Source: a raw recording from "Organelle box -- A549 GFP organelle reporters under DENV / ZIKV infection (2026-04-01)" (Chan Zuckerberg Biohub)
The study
Live A549 human lung adenocarcinoma cells, each well carrying one GFP-tagged organelle marker, were imaged in 3D on a spinning-disk confocal every 6 h, uninfected or infected with Dengue or Zika virus, with two replicate wells per condition.

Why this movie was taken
It is one field of an uninfected control well (C1), one of 16 uninfected fields with this marker, for comparison with the Dengue and Zika fields; it was not chosen for what it shows. Left panel: GFP-tagged EEA1, a marker for early endosomes, as a maximum projection that may not span the whole cell depth, shown with gamma 0.7 and fixed contrast; the brightest parts can saturate. Right panel: label-free phase of the same field, one plane, reconstructed from brightfield. There are no separate nuclear or membrane channels. Scale 0.352 µm per pixel (each panel about 210 µm wide). Only 4 frames, at 0, 6, 12 and 18 h after the first frame, so cells can move, divide or detach unseen between frames. No correction for bleaching, drift or focus was added.

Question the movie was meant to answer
What do the EEA1 signal and the cells' shape, number and arrangement look like without virus over 18 h, and do they change?

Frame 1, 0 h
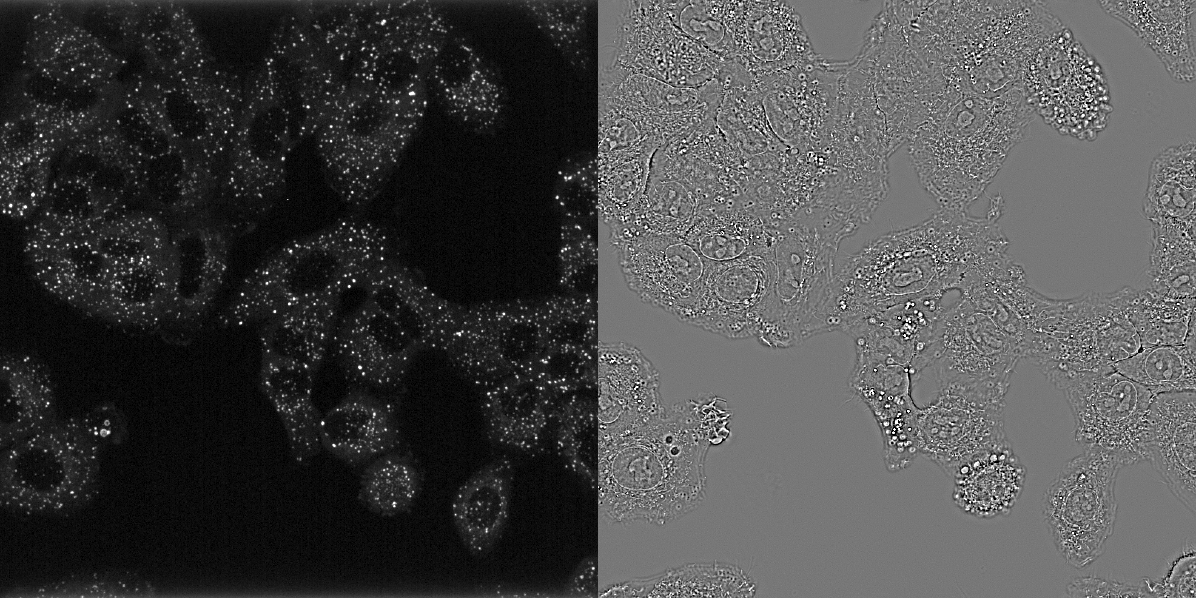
These A549 lung epithelial cells are sorting what they take in through a large, dispersed population of early endosomes. Newly internalised vesicles carry Rab5, which, together with the lipid PI3P, is known to recruit EEA1 from the cytosol. EEA1 is a long coiled-coil tether that captures incoming vesicles so they can fuse. Cargo is then recycled to the surface or sent toward late endosomes as EEA1 is lost. Dengue and Zika viruses typically enter by endocytosis and need endosomal acidification to fuse, so this uninfected well shows how the compartment and the cells behave without virus.

At 0 h the pathway looks ordinary: EEA1-GFP marks many separate puncta throughout the cytoplasm over a faint haze, probably the unbound cytosolic pool, while nuclei stand out as dark areas. The few puncta over nuclei probably lie above or below them in the projection. Puncta differ in brightness, consistent with endosomes of different size or EEA1 load, and no collapse into one perinuclear cluster is evident.

The cells form spread epithelial islands covering about two thirds of the field, with open space left for growth and migration. Two rounded, granular cells sit at island edges, and the cytoplasm around two neighbouring central nuclei is packed with refractile granules that EEA1 does not mark, perhaps lipid droplets. A crumpled, probably dying fragment clings to the lower-left island and holds large, ring-shaped EEA1-GFP bodies unlike those in the spread cells. A smooth dome at the lower-right corner may be a cell rounded for mitosis. The control thus already includes stress, death and perhaps division that are not viral.

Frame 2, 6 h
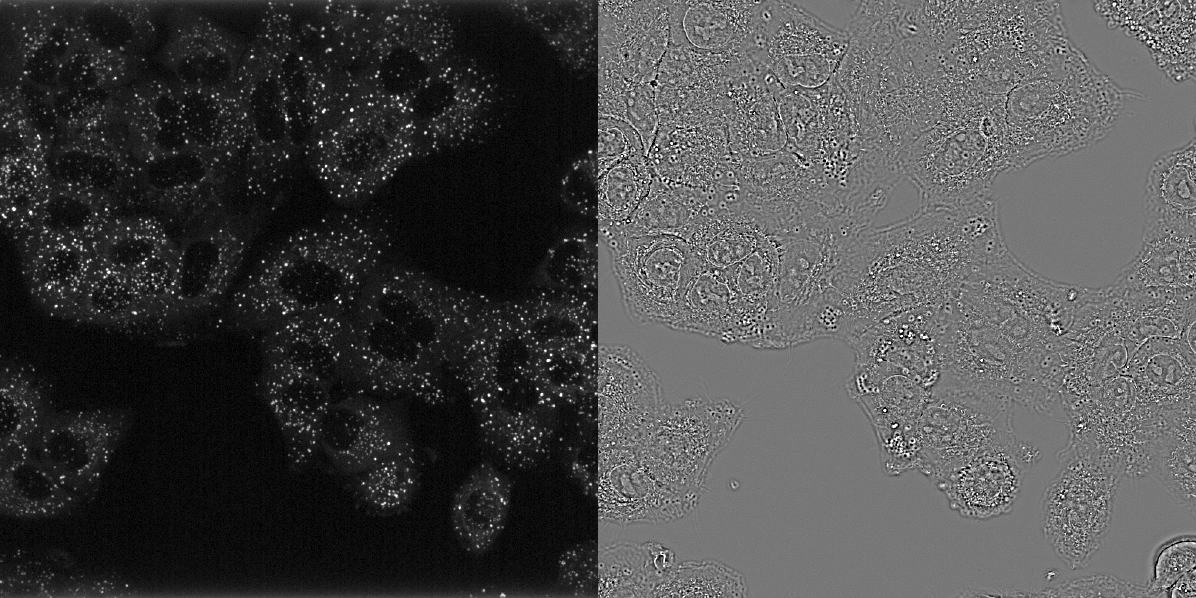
The island-edge cells are spreading onto open substrate, and some cells have probably divided, while their early endosomes remain dispersed. Cover rises from about 66% to 72% of the field. At the upper island edge a flattened cell with a pointed protrusion now occupies the place of the rounded, granular one. If it is the same cell, it was attached and viable, which weakens my suggestion of stress. Actin-driven protrusion and new adhesions probably drove this, though a neighbour could have moved in unseen. Across the gap, a previously flat cell has become coarsely granular with a blebbed edge, so edge cells can change in either direction.

In the lower-left island two nuclei of about 115–130 µm² now lie where one of about 190 µm² lay, as expected of daughters, and the packed left group shows four nuclei instead of three. At the lower-right corner two smooth domes press together across a sharp cleft, probably a pair just completing cytokinesis, though the field edge cuts them. The central cleft has largely closed, the crumpled fragment has left its place, and the granule-rich cells and lower compact cell persist.

EEA1-GFP still marks separate puncta around dark nuclei, with no general perinuclear collapse. The brightest puncta in the cell beside the newly spread one are brighter than at 0 h, perhaps from endosome fusion or greater EEA1 loading, but changed height or focus could contribute.

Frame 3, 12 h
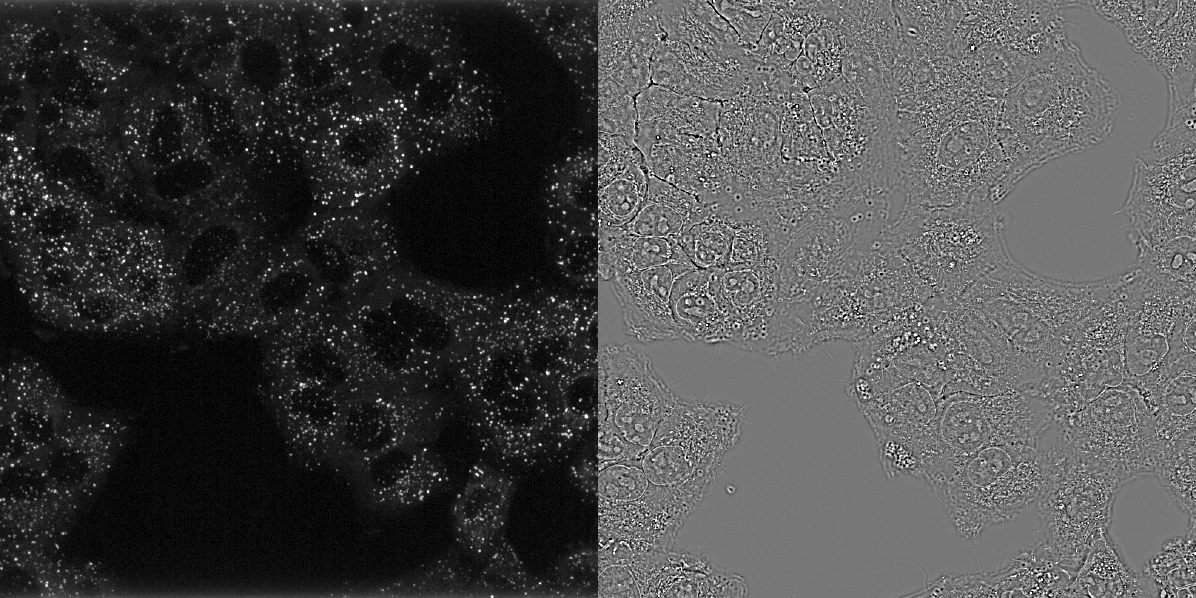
The islands are joining into a more continuous sheet as their cells spread and probably multiply, while the early endosomes stay dispersed. Cells now cover about 78% of the field. The central cells have filled the remaining opening against the upper island, and the lower-left island has met the cells below it. The lower-right cell, which touched the sheet mainly at its tip before, now also contacts cells arriving from below, and together they fence off a small hole. Adhesion and migration probably drive this. Unseen divisions probably help, because the packed left group now shows six nuclei where four lay at 6 h, although cells could also have moved together. The smooth corner pair has given way to flatter, granular cells, as expected after cytokinesis.

The compact lower granular cell, if it is the same one, has flattened, so its rounding was reversible. The upper cell's pointed protrusion has given way to a broad margin, and the blebbed cell across the gap is flat again. The smooth, inward-curved edge around the remaining gap may reflect contractile actin spanning several cells, but its lower margin has advanced only a few micrometres since 0 h. The refractile granules persist without spreading to neighbours.

EEA1-GFP remains in many separate puncta around dark nuclei. Across the field their density, brightness and apparent size match the earlier frames, so the compartment appears to expand in step with the sheet rather than being remodelled.

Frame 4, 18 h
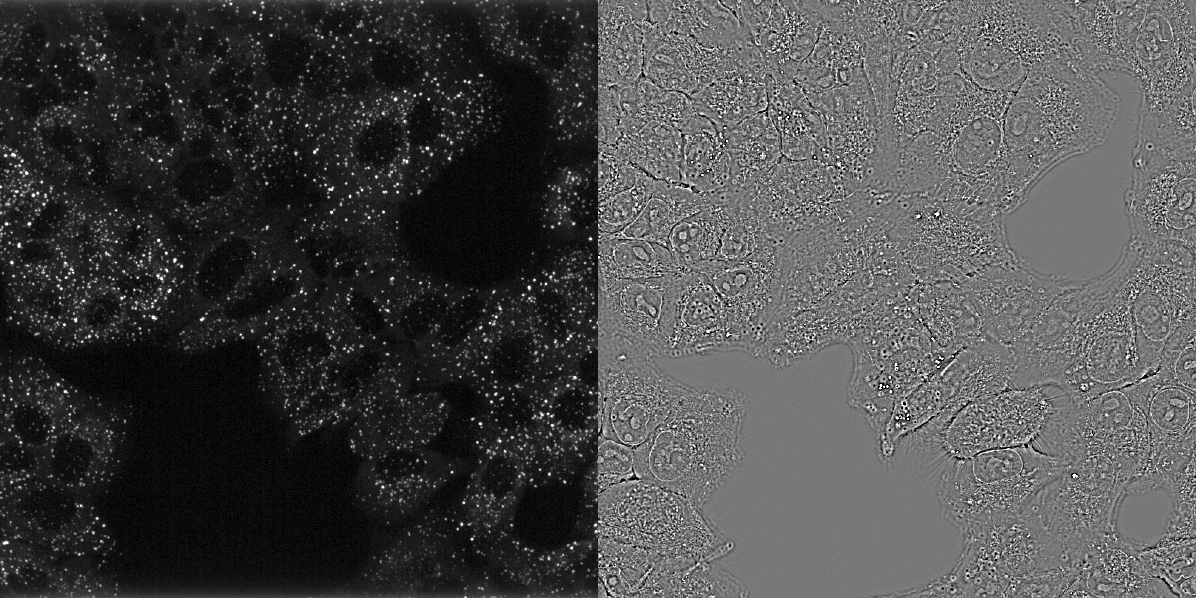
The sheet keeps closing while one cell near the lower right of the central island contracts, perhaps on entering mitosis. At 12 h this position held a flat cell with a clear nucleus. Now a compact, granular cell there shows no nuclear outline and is pulling away from its surroundings, leaving retraction fibres. EEA1-GFP haze and fine puncta fill its interior with no dark nucleus, as expected if the nuclear envelope has broken down and cytosolic EEA1 has entered that space. But the cell is elongated, without the smooth, round rim of rounded, mitotic-looking cells in other control fields, and the compact lower cell at 0 h also lacked a dark nucleus. Early rounding or contraction over a masked nucleus both remain possible. A narrow, straight-edged cell beside it may also be under tension.

Elsewhere, cover reaches about 82% of the field. Cells have met across the upper end of the upper-right gap, which shrinks from about 2,300 to 1,450 µm². The small lower-right hole falls from about 480 to 200 µm² and becomes rounder, and the pocket between the two left islands at the field edge has filled. The packed left group still shows six nuclei. The refractile granules persist but are more scattered.

EEA1 endosomes remain dispersed around the dark nuclei of interphase cells, and their density and brightness are close to those at 0 h. Over 18 h the cells' arrangement has therefore changed far more than the endosome pattern.

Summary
These A549 cells sort internalised cargo through many separate early endosomes. In the known pathway, Rab5 and PI3P recruit EEA1, which tethers vesicles for fusion before cargo is recycled or sent toward late endosomes. At 0 h, EEA1-GFP marked dispersed puncta around dark nuclei, and it kept that arrangement throughout, although vesicle traffic cannot be followed at 6 h intervals.

The larger change was in the epithelium, which grew from about 66% to 82% of the field. At 0 h the cells formed islands with rounded, granular cells at some edges. By 6 h the upper edge cell had apparently spread, the central cleft had largely closed, and paired nuclei and a cleft pair of rounded cells suggested recent divisions. By 12 h the lower granular cell had apparently flattened and the islands had joined, leaving smooth-edged gaps. By 18 h cells had closed the upper end of the upper-right gap and the small lower-right hole had shrunk, while the large lower-left space remained open. Spreading, migration and probably proliferation drove this. One cell had contracted by 18 h, leaving retraction fibres, possibly on entering mitosis.

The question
The movie answers this partly. All four frames show that without virus, EEA1 endosomes stay punctate and dispersed, with no general perinuclear clustering, enlargement or loss. Puncta stay at about 50 per 1,000 µm² of cell, with the same median brightness and apparent diameter, and mean EEA1-GFP signal varies by only about 5%, so bleaching is not evident; sizes near the resolution limit could still hide small changes. Cells do differ in punctum brightness. Cell shape and arrangement clearly change: islands spread and join between 0 and 12 h, and gaps narrow by 18 h. Cell number probably rises: the packed left group goes from three visible nuclei to four, then six at 12 and 18 h, and one large lower-left nucleus is replaced by two smaller ones by 6 h. Cells can cross the field's edges, however, and no division was followed from start to finish. I saw no widespread rounding or cell loss, only one probable dying fragment. One field cannot give the normal range or a viral difference; the other control and infected fields are needed.

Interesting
1. The contracted cell at 18 h has fine puncta and haze but no clear dark nucleus. Mitosis would fit, and clathrin-mediated uptake is known to shut down in early mitosis [PMC3924242]. My confidence is low, because the cell is not round like the mitotic-looking cells in other control fields, and the lower compact cell also hid its nucleus at 0 h. The cleft pair of smooth domes at the lower-right corner at 6 h is the better candidate for division, though cut by the field edge. Imaging every few minutes with a DNA dye would test both.

2. The smooth, inward-curved gap margins suggest a multicellular contractile actin cable; in other epithelia, inward-curved (concave) edges favour purse-string closure [PMC12527913]. The lower margin of the upper-right gap has the same arc from 0 h and advanced only about 6–7 µm in 18 h, so much of that gap's narrowing came from its other sides. I am moderately confident of shared edge tension, less so of its source. Actin and myosin imaging, laser cutting and myosin inhibition would separate it from protrusive crawling.

3. The packed cells on the left hold about twice the field's punctum density, roughly 100 per 1,000 µm², at every time point, including 0 h. Because the difference is present before the group becomes more crowded, later crowding is unlikely to have caused it. Their haze is also brighter and puncta overlie their nuclei, so greater cell height or uneven EEA1-GFP expression is at least as plausible as altered endocytosis. Full-depth volumes, total GFP per cell and transferrin uptake at controlled densities would test this.

